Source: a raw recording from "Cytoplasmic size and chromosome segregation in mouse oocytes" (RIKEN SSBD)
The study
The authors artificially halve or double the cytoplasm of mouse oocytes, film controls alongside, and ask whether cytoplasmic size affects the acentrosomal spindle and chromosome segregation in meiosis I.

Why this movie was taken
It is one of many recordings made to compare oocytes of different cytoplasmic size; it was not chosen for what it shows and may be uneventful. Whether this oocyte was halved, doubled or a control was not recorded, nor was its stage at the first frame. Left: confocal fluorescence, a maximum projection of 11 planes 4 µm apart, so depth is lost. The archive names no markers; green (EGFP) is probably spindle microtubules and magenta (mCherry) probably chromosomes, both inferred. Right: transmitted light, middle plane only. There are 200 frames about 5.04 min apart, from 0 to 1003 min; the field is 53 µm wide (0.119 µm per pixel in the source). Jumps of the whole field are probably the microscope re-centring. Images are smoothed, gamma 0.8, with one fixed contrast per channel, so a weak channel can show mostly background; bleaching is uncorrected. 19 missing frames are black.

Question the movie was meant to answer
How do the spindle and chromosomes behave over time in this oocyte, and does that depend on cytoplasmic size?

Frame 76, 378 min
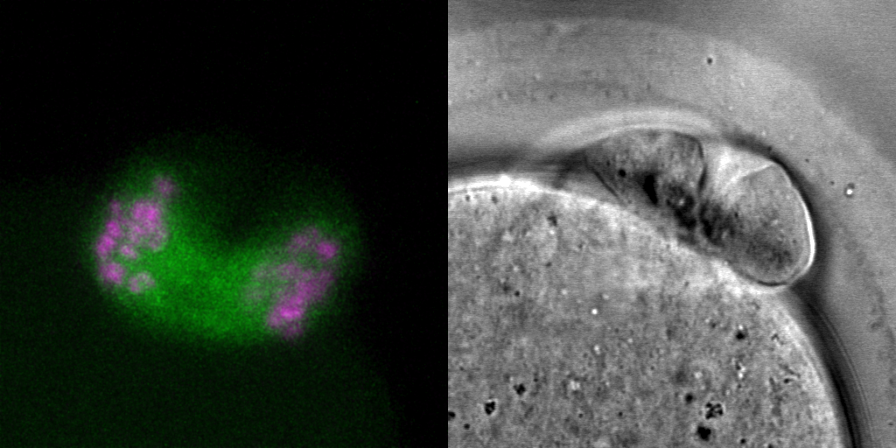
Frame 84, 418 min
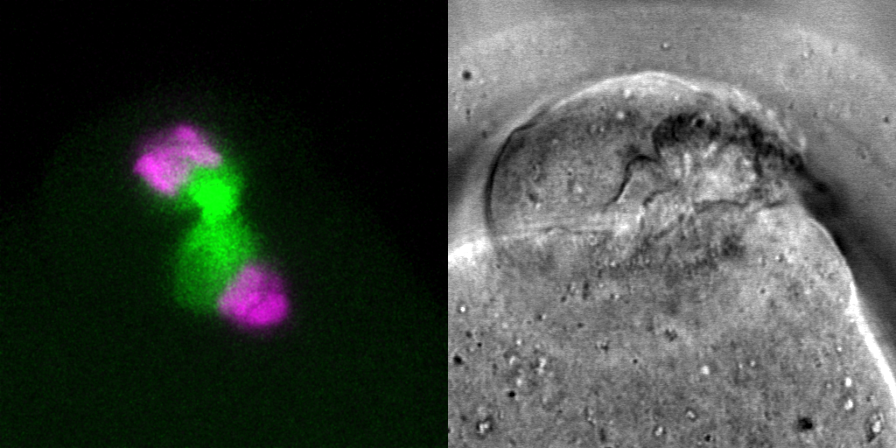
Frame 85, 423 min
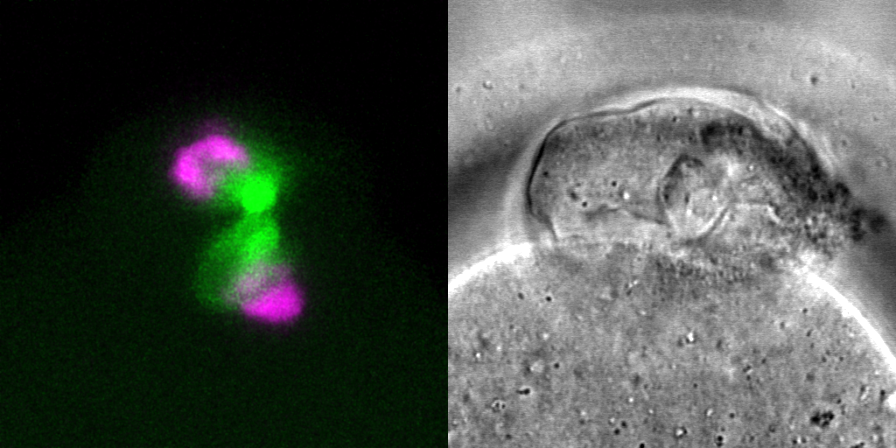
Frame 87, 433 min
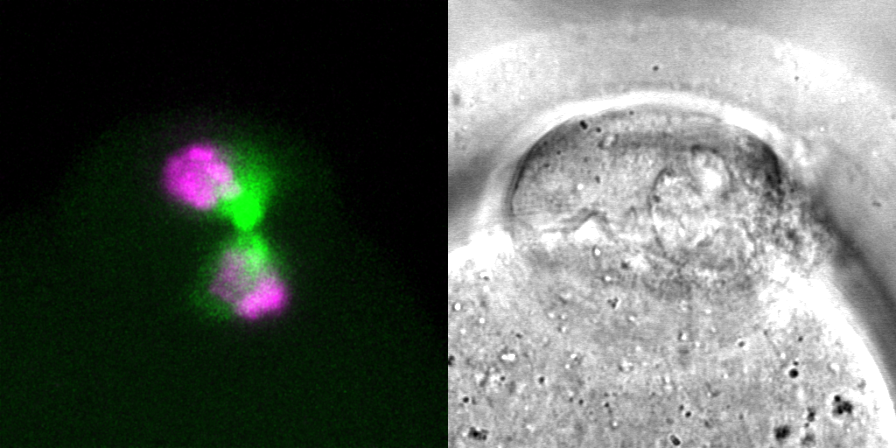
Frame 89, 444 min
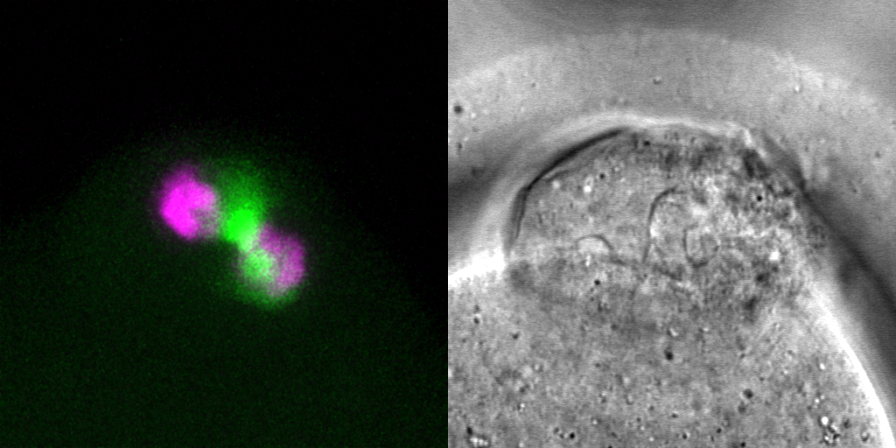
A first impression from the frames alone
Spindle lying along the cortex raises two cortical lobes within one frame interval; one is then taken back. Seen: the outline is smooth at 368-373 min. At 378 min two large lobes have risen, each over one separating chromosome set. Both persist at 398 min. By 413-418 min only one lobe remains, its set outside and the other set back within the oocyte contour, and the spindle has turned inward. Known: mouse meiosis I usually extrudes one small polar body from a spindle with one pole at the cortex. Unstable attraction of both chromatid sets to the cortex, followed by a random choice of side, is described for meiosis II (cited in the notes). Inference: the same symmetry breaking may rescue a parallel meiosis I spindle, at the cost of an oversized polar body about 35 µm across face on. The speed of the outgrowth suggests a cortex primed to yield at anaphase onset.

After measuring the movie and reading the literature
Egg raises two bulges, keeps one polar body
In this mouse egg, and clearly in one of the other two that could be checked, two bulges appear at the surface within about five minutes as chromosomes part in the first division, but only one becomes the polar body, much as is already known for the second division.

What this cannot show comes first. There is no depth, no membrane, actin or GTPase marker, no treatment label, and no clean control with a perpendicular spindle. The cause of what follows is therefore untested.

A mouse oocyte normally buds off one small polar body. In this movie the anaphase I spindle lies along the surface: 82-90 degrees from the cortical normal at frames 69-75, after a stretch when it was short or tilted (projection). At 373 min the chromosome sets are 12.5 µm apart and the outline is smooth. At 378 min they are 20.3 µm apart and two lobes stand 6-8 µm high beside a cleft over the midzone. Two lobes last until 408 min. By 418 min the right lobe has widened and merged into the oocyte, its set lies within the oocyte contour, and the left lobe becomes the polar body.

The first reader's sequence is largely real, with corrections. The left set is partly outside its lobe in the first frame. The turn of the axis, to 65 degrees, later swings back, and a field jump falls within it, so whole-oocyte rotation may contribute. Granular material from the cleft may have been shed. The polar body is not shown to be oversized.

Two lobes at anaphase I are clear in 2 of 3 testable oocytes and probable in the third. In L6 they appear in the first frame after a smooth outline, beside a parallel spindle; but the inner set is never seen in the second lobe, which rounds up as a sphere of about 10 µm without visible chromosomes. In L9 the spindle was not clearly parallel. L35 lacks the relevant frames.

Projection can misplace a chromosome set relative to a lobe, and the single midplane of transmitted light could cut one folded outgrowth into two outlines; the green projection at 81-82 is a single notched dome. It could not easily make a separate sphere, as in L6. Missing frames do not explain the sudden rise.

Best reading, about 0.65: bulging on both sides of a one-sided midzone furrow, followed by symmetry breaking. The sequence is seen; drive by each set, instability and random choice are inferred. For meiosis II it is printed and tested (PMC8448345). For meiosis I, non-perpendicular cortical spindles dividing asymmetrically are printed (PMC6168559), and turning of parallel spindles has been suggested. What is left as new is the transient second lobe in meiosis I and its two fates, one oocyte each. The likely source paper could not be opened.

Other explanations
1) One outgrowth split by the one-sided midzone furrow: for, the single broad green dome with a shallow notch, and the inner set outside the second lobe in L6; against, separate curved outlines and, in L6, a separate sphere. Needs 3D membrane imaging; not testable here. 0.22. 
2) Blebs or herniation from micromanipulation, injection or light: for, granular material in the main movie and the anucleate sphere in L6; against, lobes flank the midzone at anaphase in the testable movies, and spindles form afterwards on both sides in the main movie. The field follows the chromosomes, so blebs elsewhere on the oocyte could have been missed, and treatment is unrecorded. 0.08. 
3) Oocyte rotation or a stage jump making a lobe seem to vanish: for, the jump at frames 82-83 and the later swing-back of the axis; against, merging outlines at frames 82-84 and no return of the lobe in the frames viewed. 0.05.

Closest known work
PMC8448345 (opened; passages): mouse anaphase II. Two protrusions over the two DNA clusters, cortex between them invaginated, spindle rotates, protrusion over the internalised cluster collapses at 35-45 min. Same sequence and similar timing; differs in meiosis II, with RhoA/Cdc42 tests.
PMC6168559 (opened; passages): nearest for meiosis I. Non-perpendicular cortical spindles occur in untreated oocytes; if one pole anchors after anaphase onset, migration and protrusion give asymmetric division (n=13, Fig. 8f); if neither protrudes, cleavage is near-symmetrical. Protrusion always began in anaphase-1. It reports two empty protrusions for meiosis II, and says earlier findings (its ref. 16, Elbaz 2010, not opened) suggest a parallel meiosis I spindle that turns 90 deg after anaphase. The passages read describe no second lobe that is lost. 
Left as new after these: the transient second lobe in meiosis I, and its different fates in two oocytes.
PMC3179692 (opened): meiosis II cap protrusion plus unilateral furrow drive rotation.
PMC3690527 (opened): two Cdc42-GTP protrusions in anaphase II; the first polar body can form without Cdc42/N-WASP, which warns against carrying the meiosis II mechanism over.
PMC7341875 (opened): control first polar body width 41-43% of oocyte diameter, 'large' above 50%; 35 µm would be 44-47% of an assumed 75-80 µm oocyte. The oocyte here was not measurable.
PMC12457643 (opened): EGFP-MAP4 and H2B-mCherry in related work; supports only the marker guess.

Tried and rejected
A check failed on a missing module and was rerun as a check. Whole-movie chromosome spread was too coarse after the sets part and was replaced by two-cluster tracking; at frame 74 and before separation that split is meaningless. The faint green contour at level 18 followed noise in places; low-range maps were used. Nearest-cortex angles after lobes form show no turn and are reported, but not relied on because the outline itself changes. Near-round spindles give meaningless angles. Treatment comparison and lobe volumes were impossible. Missing tests that the mechanism needs: 3D membrane, F-actin and myosin II imaging at short intervals, perturbation of Cdc42 or RhoA, and a perpendicular-spindle control.

